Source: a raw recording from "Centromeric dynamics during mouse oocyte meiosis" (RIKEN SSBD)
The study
A collection of confocal time-lapses of mouse oocytes in meiosis, made to follow SUMO, PIAS ligases, the protein Sgo2 and the phosphatase PP2A at centromeres, and centromeric cohesion.

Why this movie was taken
It is one of several recordings of oocytes expressing PP2A-B56-mNeonGreen (green; B56 is a regulatory subunit of PP2A, isoform not stated). Magenta is H2B-mCherry, marking chromosomes. No drug or other treatment is stated. One field, both channels overlaid, about 30 µm wide (0.068 µm per pixel). Each frame is a maximum projection of 10 planes 2.7 µm apart, so depth is lost and overlapping objects merge. 234 frames, about 4.3 min apart, 0 to 1002 min; the stage at the first frame is not recorded. Jumps of the whole field are probably the microscope re-centring on the chromosomes. Frames are smoothed, gamma 0.8, with one fixed contrast per channel for this movie, so a weak channel may show mostly background. Bleaching is uncorrected. One frame is missing and black. The recording was not chosen for what it shows and may be uneventful.
Question the movie was meant to answer (inferred from the record): where is PP2A-B56 relative to the chromosomes, and do its location and brightness change over the recording?

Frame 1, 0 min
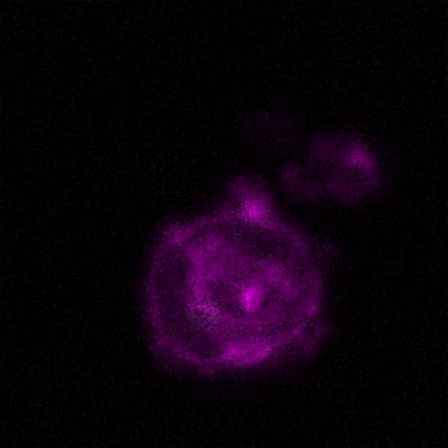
Mouse oocytes wait in prophase I with homologous chromosomes paired inside a large nucleus, the germinal vesicle. On resumption of meiosis, the envelope breaks down, the chromosomes condense into bivalents, a spindle aligns them, and anaphase I separates the homologues. Sister chromatids must stay joined, so cohesin at centromeres has to survive separase. From other work, Sgo2 recruits PP2A-B56 there, and the phosphatase keeps the cohesin subunit Rec8 dephosphorylated and hard to cleave. B56 also helps stabilise kinetochore-microtubule attachments through BubR1. The recording asks when and where PP2A-B56 joins the chromosomes.

This oocyte is most likely still in prophase arrest. H2B-mCherry shows no separate bivalents; instead chromatin wraps a sphere about 12 µm across, probably the nucleolus, in a rim with patches over its surface. Such perinucleolar chromatin is typical of fully grown, transcriptionally quiet oocytes. The brightest clumps are probably chromocentres, where pericentromeric heterochromatin gathers, and a dimmer mass nearby is probably more chromatin, perhaps on a smaller nucleolus. The nuclear envelope is unlabelled, so its integrity is inferred.

PP2A-B56 forms no set of centromere-like foci. Its signal is barely above background except in one compact round body about 1.5 µm across, in or over the presumed nucleolus. A single body cannot mark 40 centromeres; it may be a nuclear or nucleolar body that holds the reporter. Elsewhere the phosphatase may be excluded from the nucleus, not yet recruited, or still weakly expressed.

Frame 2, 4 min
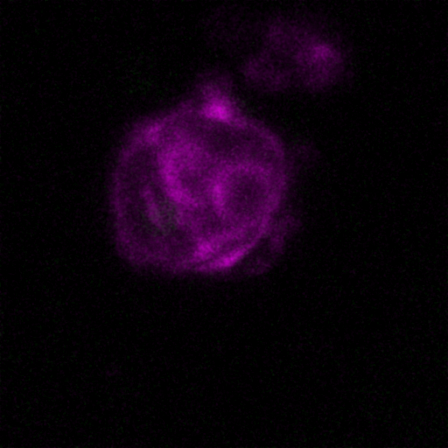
The oocyte still appears to be in prophase arrest, with its chromatin wrapped around the presumed nucleolus. The H2B-mCherry rim keeps its diameter of about 12 µm, the bright clump at its edge persists and the neighbouring chromatin mass stays at much the same distance. No bivalents have resolved, so condensation has not visibly begun. The nucleus and its neighbour shift together across the field, which is probably re-centring rather than nuclear migration.

Chromatin on the nucleolar surface looks rearranged: the central clump is dimmer and now lies on an arc around a rounded chromatin-poor area about 4 µm wide. The nucleolus may have rotated slightly, or its surface chromatin may have moved, but with planes 2.7 µm apart a small change in focus could produce the same pattern.

PP2A-B56 still forms no centromeric foci. The compact round body persists, about 2 µm across and slightly brighter, and it moves with the presumed nucleolus. The rest of the nuclear area is no brighter than the cytoplasm just beyond it and a little darker than cytoplasm farther out, so most of the reporter is probably still kept out of the nucleus.

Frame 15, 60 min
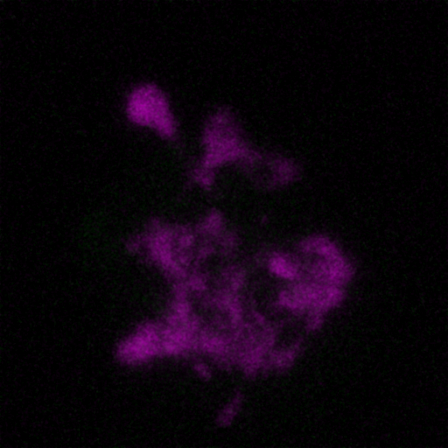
The oocyte has left prophase arrest and resumed meiosis. The H2B-mCherry shell was still a sphere at 17 min and by 22 min had collapsed into a compact, spiky mass, so the nucleolus it wrapped has probably disassembled as Cdk1 activity rose.

PP2A-B56 marked this step. Its signal in the sphere crept up to 13 min, then at 17 min filled the whole sphere and the smaller body beside it, and by 22 min most of it was gone. Reporter from the cytoplasm was probably admitted as the nuclear barrier failed, and bound briefly to nucleolar material before that dispersed. Germinal vesicle breakdown therefore probably falls at about 13-22 min, though the envelope is unlabelled. The filling of the neighbour supports its identity as a smaller nucleolus, whose chromatin then contracted from an arc into a rounded clump.

From 34 min the chromatin opens out more slowly, and by 60 min it is a network of clumps spread over roughly 15 by 23 µm. Condensation is probably separating the chromosomes, while newly forming microtubules may be pushing or pulling them apart. Distinct bivalents are not yet resolved.

PP2A-B56 still forms no foci on this chromatin. From about 40 min it instead makes a faint diffuse cloud over and around the chromosomes, with a small patch at its edge, so the phosphatase is in the chromosomes' surroundings before any centromeric recruitment is detectable.

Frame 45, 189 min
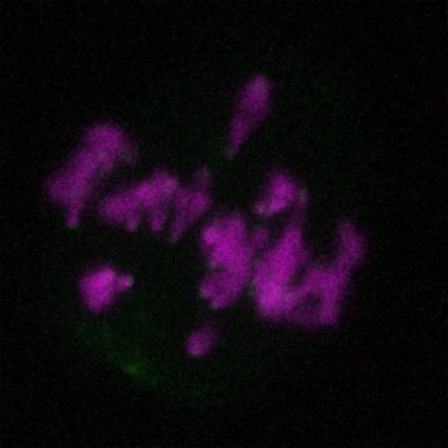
The oocyte has moved into prometaphase I, and PP2A-B56 now reaches the chromosomes. The chromatin network broke into clumps that surrounded a chromatin-poor centre at 103-125 min, probably chromosomes on the surface of a forming microtubule mass. By 168 min some had become rods, and now many form an irregular band about 22 µm long, with several still outside it. This suggests a spindle is becoming bipolar and congression is under way but incomplete.

Narrow tips project from several chromosomes. Mouse chromosomes are telocentric, so these are probably centromeric ends pulled by kinetochore microtubules. PP2A-B56 foci first appear at about 95-108 min, when a few dots stand out, and by 116-129 min there are some two dozen, many facing the chromatin-poor centre. Both their number and their brightness rise to 189 min, and they sit on many of the tips rather than where H2B-mCherry is brightest, which argues against bleed-through. Recruitment thus begins roughly 80-90 min after the nucleolar collapse, as chromosomes individualise; rising expression could contribute, and cohesion protection and attachment stabilisation cannot be told apart here.

A diffuse PP2A-B56 patch beside the chromosomes also brightened by 168 min; its identity is unclear.

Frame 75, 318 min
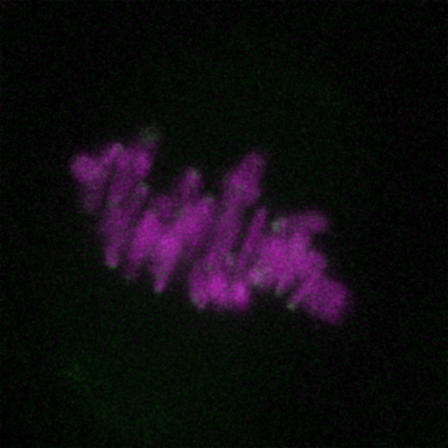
The oocyte has moved through late prometaphase I and now has most bivalents in a ragged plate about 21 µm long. Congression was gradual: at 211-232 min the chromosomes were still widely scattered, from 254 min they gathered into a denser band, and the last clear outliers, still apart at 297 min, had joined by 318 min. Many bivalents are now slender rods lying nearly parallel across the plate, which suggests that their homologous kinetochores are being pulled toward opposite poles, with chiasmata and arm cohesion resisting. The spindle is unlabelled, so its axis is inferred from this orientation.

PP2A-B56 is accumulating on the chromosomes as they align. Foci remain on many tips and now face outward on both sides of the plate, supporting their identity as centromeres under opposing tension, and the brightest are about a quarter stronger than near 189 min. A weaker signal also spreads along the bivalents, so the mean over chromatin has roughly doubled while the cytoplasm has changed little; rising expression alone would brighten both. The phosphatase is thus in place before anaphase, where it could protect Rec8, stabilise attachments or both. The diffuse PP2A-B56 patch has weakened and lies beyond one face of the plate, perhaps near a spindle pole.

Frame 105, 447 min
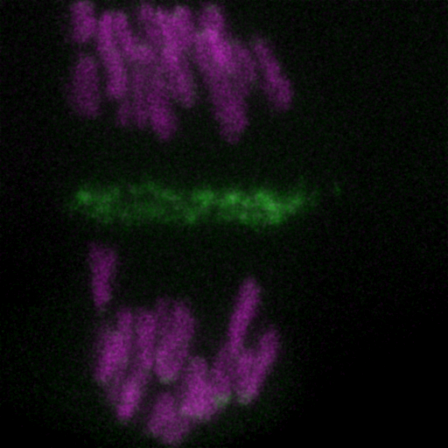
The oocyte has entered anaphase I. After the plate held, ragged and slowly turning, for nearly two hours, it tilted and loosened at 434-439 min, and the homologues had separated by 443 min. Probably APC/C activated separase, which cleaved arm Rec8 and freed the chiasmata. Two sets of rods stood at least 13 µm apart at 443 min and now lie about 20 µm apart, with no chromatin bridge between them. Their arms trail toward the midzone, as expected when telocentric chromosomes are pulled centromere-first, and one rod in one set lags.

PP2A-B56 has appeared at a new site midway between the sets: a row of separate dots at 443 min that has fused into a band about 16 µm wide. It lies where the central spindle should form, and its peaks are about twice as bright as the metaphase foci. In mitotic cells a KIF4A-PP2A-B56 complex acts at the anaphase central spindle (PMC7108865), where it opposes Aurora B phosphorylation; a similar role here is a guess. The band also shows that the faint centromeric signal was not simply due to too little reporter.

PP2A-B56 foci remain at poleward tips of both sets, while the spread-out chromosomal signal has weakened since metaphase. Some phosphatase therefore probably stays at centromeres, where it could protect the Rec8 joining sisters.

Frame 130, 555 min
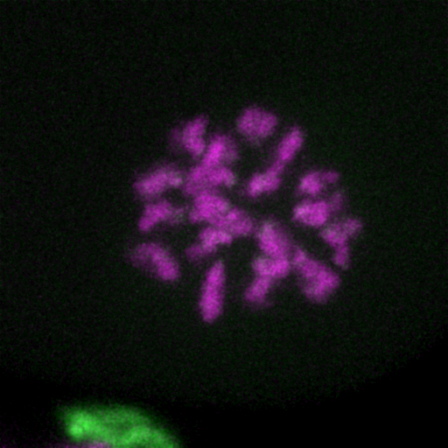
The oocyte has divided asymmetrically and gone straight into meiosis II. By 464 min the retained chromosomes had drawn into a dome, and by 482 min into a tight cap about 11 µm wide. They loosened from 499 min and scattered quickly between 520 and 538 min. Now short, condensed chromosomes spread over about 15 µm, so this is probably prometaphase II, or an early plate seen nearly end-on. They never visibly decondensed; in other work, Cdk1 activity recovers without an intervening S phase. Some paired shapes suggest sisters are still joined, though overlap prevents proof.

The central-spindle PP2A-B56 band narrowed to about 8 µm and brightened sharply by 464 min, as expected if the cytokinetic ring compressed midzone microtubules into a midbody. It persists at the oocyte's edge, and H2B-mCherry chromatin seen beside it until about 546 min is probably the polar body's.

On the retained chromosomes PP2A-B56 kept poleward foci at 451 min, then relative to H2B-mCherry fell to little more than half its late-metaphase level by 482-516 min, and has since begun to climb. In mitotic cells Cdk1 promotes PP2A-B56 binding to the chromosome scaffold RepoMan, and Cdk1 loss in anaphase reverses it (PMC4703885); a similar cycle could explain this dip. Foci and patches now mark most retained chromosomes and are probably centromeric in part, but could equally serve cohesion or attachments.

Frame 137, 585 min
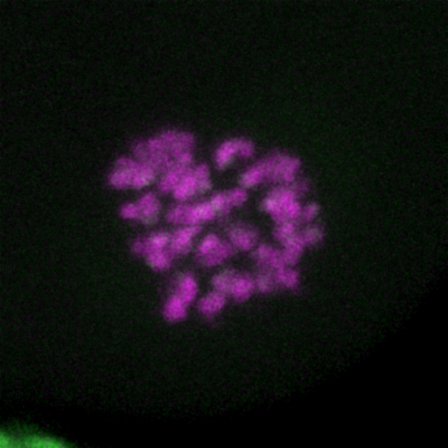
The oocyte remains in what is probably prometaphase II, and its chromosomes are still being moved around rather than held in a stable plate. Until 568 min many rods pointed outward around a sparsely filled centre, a rosette expected if arms splay from a forming spindle viewed near its pole. By 581-585 min more chromosomes fill the centre, the radial order has weakened and the group has tightened slightly, from about 15 to 14 µm. Ongoing attachment and congression could do this, but so could tilting of the spindle. No sister separation is evident.

PP2A-B56 now covers most chromosomes, with brighter spots on many, some at rod tips. Its level on chromatin is about a fifth higher than just before 555 min, while the cytoplasm has changed little, so the phosphatase is slowly building up as the meiosis II spindle forms.

The bright midzone remnant persists more than two hours after anaphase. A dark gap separates it from the oocyte's cytoplasmic haze, so it may have gone to the polar body. The presumed polar-body chromatin reappears beside it at 563-568 min, so its earlier loss reflected the field of view.

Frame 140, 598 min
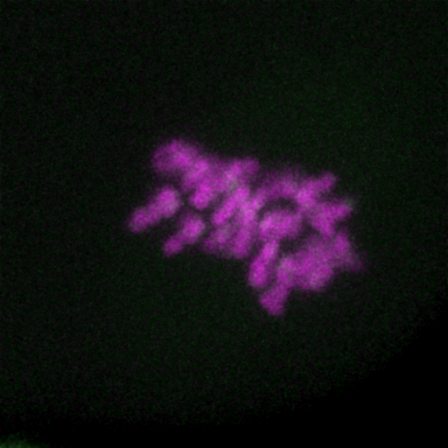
The oocyte's meiosis II chromosomes now look like a plate turning toward edge-on view. Over 13 min, the rounded group, about 14 µm across, narrowed steadily into an oblique band about 14 µm long and 9 µm wide, and many rods came to lie roughly parallel across it. Because the long dimension did not shrink, spindle tilt probably explains more of this than inward congression, though both may contribute. This favours the earlier alternative of an early plate seen nearly end-on. The edges remain ragged, so alignment is probably incomplete, and no two sets separate as they would in anaphase II.

PP2A-B56 lies on all the chromosomes, clearest toward the middle of the band. On several rods at the band's edge, it is stronger toward the inner end while the outer tip is weak. This fits centromeres held near the equator with arms trailing outward. Relative to H2B-mCherry, PP2A-B56 does not change over these minutes.

The midzone remnant is leaving view as the oocyte's edge shifts the same way, so its loss is not evidence of disassembly.

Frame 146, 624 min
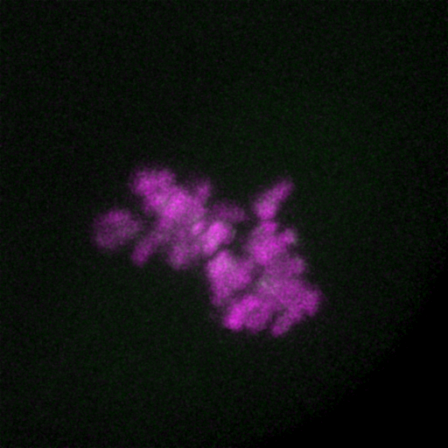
The oocyte's meiosis II chromosomes are still being rearranged, and there is no settled metaphase plate yet. The group reopened to about 10 µm wide at 602 min before narrowing again. My earlier reading of a plate turning steadily edge-on was therefore too simple; the spindle may be rocking while chromosomes also move within it.

By 619 min several rods lay parallel across the band with clear gaps between them, as expected if they share a spindle axis. At 624 min that order is less clear. The band is still about 15 µm long but is pinched into two clusters, with a rounded chromosome off one end and a rod jutting from one face. The pinch divides the band along its length, so it does not look like sisters separating in anaphase II; uneven congression or overlap is more likely.

PP2A-B56 covers the chromosomes, with brighter patches inside the band, and holds steady over this interval at about a third above its level around 540-555 min. The midzone remnant briefly re-enters view at 615 min, confirming that it persists nearly three hours after anaphase I.

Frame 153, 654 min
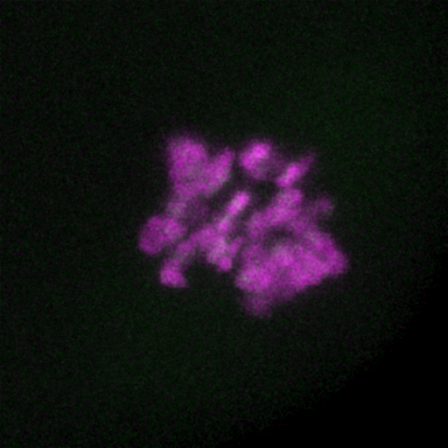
The oocyte's meiosis II spindle is still shuffling its chromosomes, with no stable plate and no anaphase II. The pinch between the two clusters was widest around 628-632 min and had partly closed by 636 min, confirming it was not sister separation. From 645 min the group loosened and widened, and it now measures about 14 by 12 µm with several gaps. Spindle tilt probably contributes, but the changing spacing between neighbours suggests that chromosomes also move individually.

One rod stood clear of one face at 632-636 min and was back against the group by 649 min, keeping its narrow tip outward. It may be congressing, though changing overlap could look similar. Mid-group rods lie parallel, as if sharing a spindle axis; one nearly 8 µm stretch is probably two chromosomes end to end.

PP2A-B56 continues to build up slowly on the chromosomes, while the cytoplasm stays level. It covers whole rods, with brighter patches mostly in rod interiors and few at outer tips. This still fits centromeres held inward with arms trailing, but the phosphatase is no longer confined to points.

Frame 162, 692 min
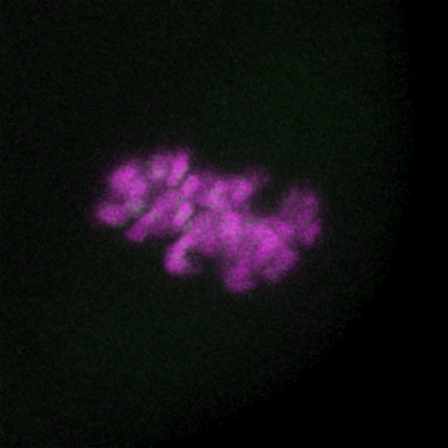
The oocyte's meiosis II chromosomes have gathered back into a band, probably through a mix of congression and spindle tilt, and there is still no anaphase II. The open 14 by 12 µm group narrowed only partly by 662-675 min, with rods still jutting from both faces, and then more clearly from 679 min, while a dense cluster at one end stayed partly separate. By 692 min that cluster is better joined to the rest, giving a ragged band about 15 µm long and 6-8 µm wide.

Individual chromosomes also moved. One rod stood apart from one face at 671-675 min and was back against the group by 679 min. A slender rod reached about 5 µm from the opposite face until 679 min, then became a short hook, perhaps because its kinetochore was drawn inward while a flexible arm trailed, or because the rod tilted.

PP2A-B56 covers the chromosomes, with brighter patches at inner ends and junctions between parallel rods, as expected for centromeres held near the equator. Its level is only slightly above that of the previous interval, but this continues a slow rise rather than simple persistence.

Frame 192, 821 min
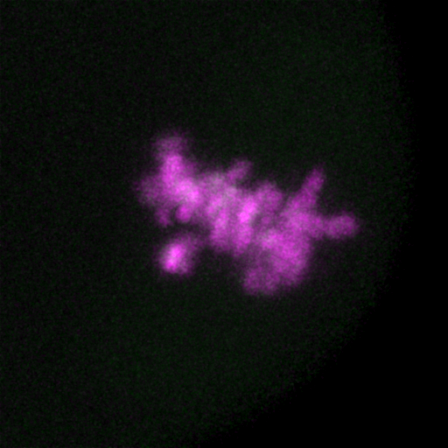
The oocyte still holds a meiosis II plate without anaphase II about six hours after anaphase I, probably under the cytostatic arrest that awaits fertilization. The band keeps its length of about 15 µm and its orientation, so the spindle is steadier than before, yet individual chromosomes remain mobile.

Slender arms splayed from one face at 735 min, and a chromosome stood off the opposite face at 757 min. By 778 min the plate was at its neatest: rods lay in two rows meeting near the midline, as expected if sisters are joined at the centromere with arms pointing outward. That order then loosened. From 817 min a compact body, now about 2.5 µm across, lies off one face, its centre some 3.5 µm from the plate's midline; it could be a chromosome losing alignment or a prematurely separated chromatid. No matching partner is evident.

PP2A-B56 has clearly increased on the chromosomes, by about a third since 692 min, while the cytoplasm stays level; relative to H2B-mCherry the gain is smaller but steady. It spreads over whole chromosomes with a brighter core along the plate. The stray body carries as bright a spot as the plate's best, so it has not strayed for want of PP2A-B56.

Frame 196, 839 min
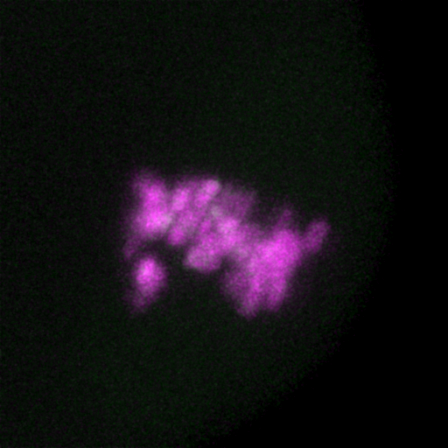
The oocyte remains in meiosis II without anaphase II, and its spindle is still reordering individual chromosomes within a plate about 14 µm long. By 830 min a rod that had projected from one end had drawn in or tilted into the group, and several mid-plate rods lay parallel with narrow gaps. That order partly persists at 839 min, suggesting a shared spindle axis rather than steady improvement in alignment.

The isolated body has not rejoined. A tail appeared on it at 826-830 min, and it is now about 4 µm long, with its brighter, broader end toward the plate and its tail pointing away. Its earlier compactness was therefore probably foreshortening. A centromere held toward the equator with arms trailing would look like this, but a single chromatid could too, so premature separation remains possible.

PP2A-B56 is little changed over these minutes and covers the plate, with brighter patches on some rods. The isolated body carries it too: its broad end is about as bright as the brightest plate regions and the tail is weaker. H2B-mCherry follows the same gradient, so this fits a centromere at the plate-facing end without proving one.

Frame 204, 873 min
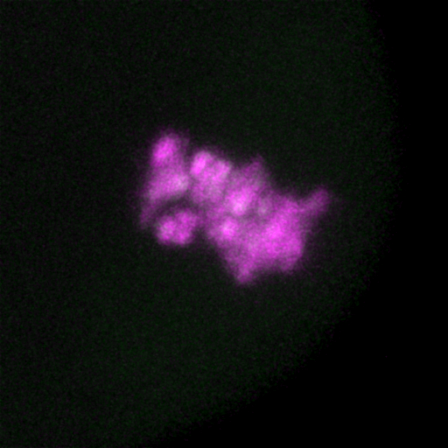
The oocyte remains in meiosis II without anaphase II, and its stray chromosome is probably being brought back to the plate. At 843 min this body was a slender rod pointing away from the plate. From 851 min it shortened and rounded up while drawing closer, and it now lies against the plate edge, about 2.7 µm wide, with a dark cleft on one side. Kinetochore pulling could do this, although tilting toward the viewer would also shorten it. It looks lobed from 860 min and two-lobed now, as two joined sisters seen near end-on would, which weakens the premature-chromatid reading without excluding it.

The rest of the plate is not settling: parallel mid-plate rods at 843 and 869 min are now shorter, rounder profiles, probably through renewed tilt, and at the same end a knob has projected from the opposite face since 851 min.

PP2A-B56 keeps its higher level over the whole plate. The returning body carries it in proportion to its H2B-mCherry, now spread over both lobes rather than in one bright spot, so this movement brings no detectable extra recruitment.

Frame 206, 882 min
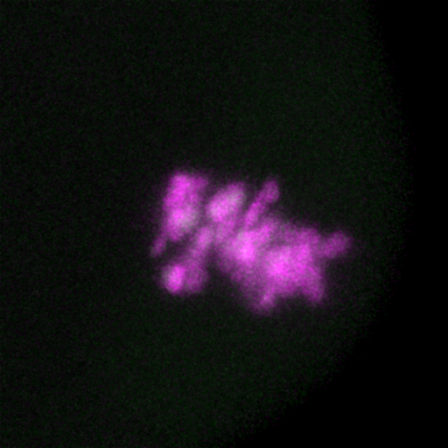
The oocyte stays in meiosis II without anaphase II, and its spindle is again rearranging chromosomes, with tilt probably exposing more rods side-on. At the looser end of the plate, rounded profiles at 873 min gave way to several slender, roughly parallel rods with clear gaps. One now reaches about 3 µm beyond the opposite face.

The stray chromosome is not settling. It overlapped the end of a rod reaching into the plate at 877 min, and now sits as a bright lobe with a dimmer neighbour, linked to the plate by a thin rod and about 1 µm farther from its midline. My reading that it was being brought back was therefore premature. The link could be its own arm or a neighbouring chromosome, so whether its sisters remain joined is unresolved.

PP2A-B56 covers the plate, brightest on an oval chromosome near the looser end and on inner rod ends. The stray lobe also carries clear signal, slightly less than the plate for its H2B-mCherry. As the two patterns largely coincide, this shows phosphatase on the chromosome rather than a resolved centromere.

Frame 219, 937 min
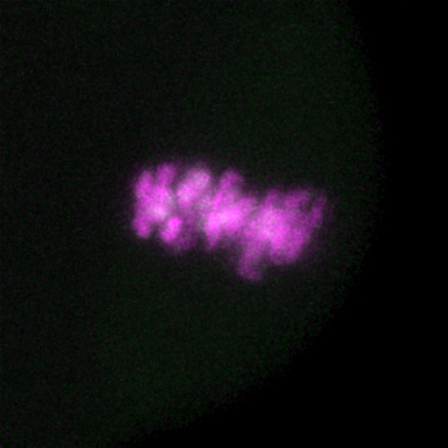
The oocyte has brought its stray chromosome back into the meiosis II plate, still without anaphase II. At 890-894 min this chromosome stood fully clear of the plate, so the rod linking it at 882 min was probably a neighbour overlapping it. It then approached, from about 4 µm to just over 1 µm from the plate's midline between 894 and 924 min, roughly 0.1 µm per minute, and has stayed at the plate edge since. Such directed, sustained movement fits kinetochore-driven congression, although tilt could exaggerate it. Return does not prove that its sisters are joined, but gives no support to a freely drifting chromatid.

The plate tightened too: it is now about 13 µm long and mostly 5-6 µm wide, with short rods side by side at the looser end. One stub still projects at the denser end, so alignment remains imperfect.

PP2A-B56 covers the plate and is still slowly rising, clearest on the oval chromosome and inner regions. The returning chromosome carried it throughout, at a near-constant proportion of its H2B-mCherry, so congression occurred with phosphatase already in place and without detectable new recruitment.

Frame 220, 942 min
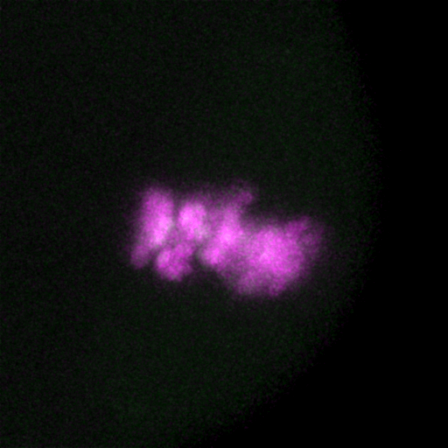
The oocyte remains in meiosis II without anaphase II, and its spindle is still reordering chromosomes within a plate that keeps its length of about 13 µm. The oocyte's edge and the plate shift together, so the spindle has not visibly moved relative to the cortex.

At the denser end, the stub projecting from one face has been drawn in or has tilted into a rounder mass with few separate rods. At the looser end, gaps have opened: two neighbouring tips now read as one rod about 5 µm long, the oval chromosome has become rounder, and the small chromosome beside it shows two lobes. Such simultaneous shape changes within one frame suggest spindle tilt as well as individual movement, so the denser end has not necessarily aligned better. The two lobes could be joined sisters or overlapping neighbours.

PP2A-B56 covers the whole plate, brightest at the looser end along the inner flank of the end rod and on and beside the oval chromosome. The inward bias still fits centromeres held near the equator, but much of the signal follows the chromatin. Its level, nearly three times that at 530-555 min, does not shift detectably in these four minutes.

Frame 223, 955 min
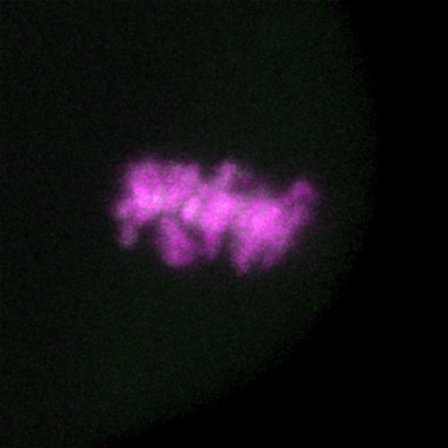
The oocyte still holds its meiosis II plate without anaphase II, and chromosome arms now splay from both faces like the teeth of a comb. The plate stays about 13-14 µm long, so its chromosomes have rearranged without separating into two sets. By 950 min the denser end, a rounded mass at 942 min, showed short arms on both faces, so much of its compactness was probably overlap. The brightest H2B-mCherry now runs along the midline, consistent with sister centromeres held near the equator and arms pointing poleward.

Single chromosomes still change quickly. A bent rod reaching about 3 µm from one face at 946 min was a short stub by 950 min, through retraction or tilt. The small two-lobed chromosome drew against the plate at 946 min, then stood out again with its broad end outward and a narrow neck inward.

PP2A-B56 stays at its raised level without changing over these minutes. It is strongest along the midline and weaker on the splayed arms, and so closely matches H2B-mCherry that overlap of chromosomes there could produce the same gradient. It fits centromeres at the equator plus a pool along the arms, but does not separate them.

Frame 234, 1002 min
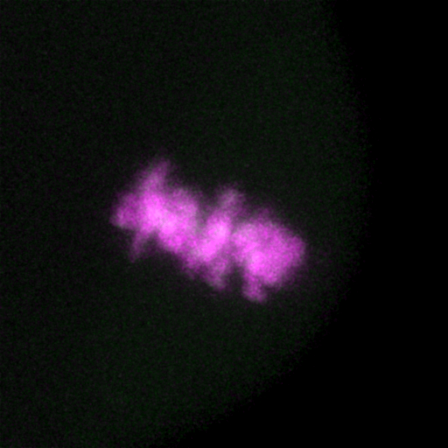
The oocyte ends the recording in meiosis II without anaphase II, more than nine hours after anaphase I, which strengthens the case for cytostatic arrest. Its stray two-lobed chromosome joined the plate by 963 min and has not visibly left since, probably through congression, though overlap could hide it.

The plate keeps its length of about 13-14 µm, but its body is narrower and has turned by roughly 10°. Its long axis points toward the nearest cortex, so the inferred spindle lies roughly parallel to the cortex, as is usual in mouse eggs. Single arms still move: a thin rod near the cortical end reached out by 980-985 min, shortened by 993 min and is gone now. Gaps have opened along the plate's length, not between two poleward sets, so sisters have not segregated.

PP2A-B56 is at its highest on the meiosis II chromosomes. Since 530-555 min its signal there has risen about threefold, or about 1.75-fold relative to H2B-mCherry, while the cytoplasm has stayed nearly level, so overlap explains only part of the gain and bleaching cannot produce it. It coats chromosome bodies rather than marking separate centromeric points. In other work, pericentromeric cohesin is not robustly protected during metaphase II arrest (PMC12436617), so this accumulation should not be read as protection; it may serve attachments or chromosome arms.

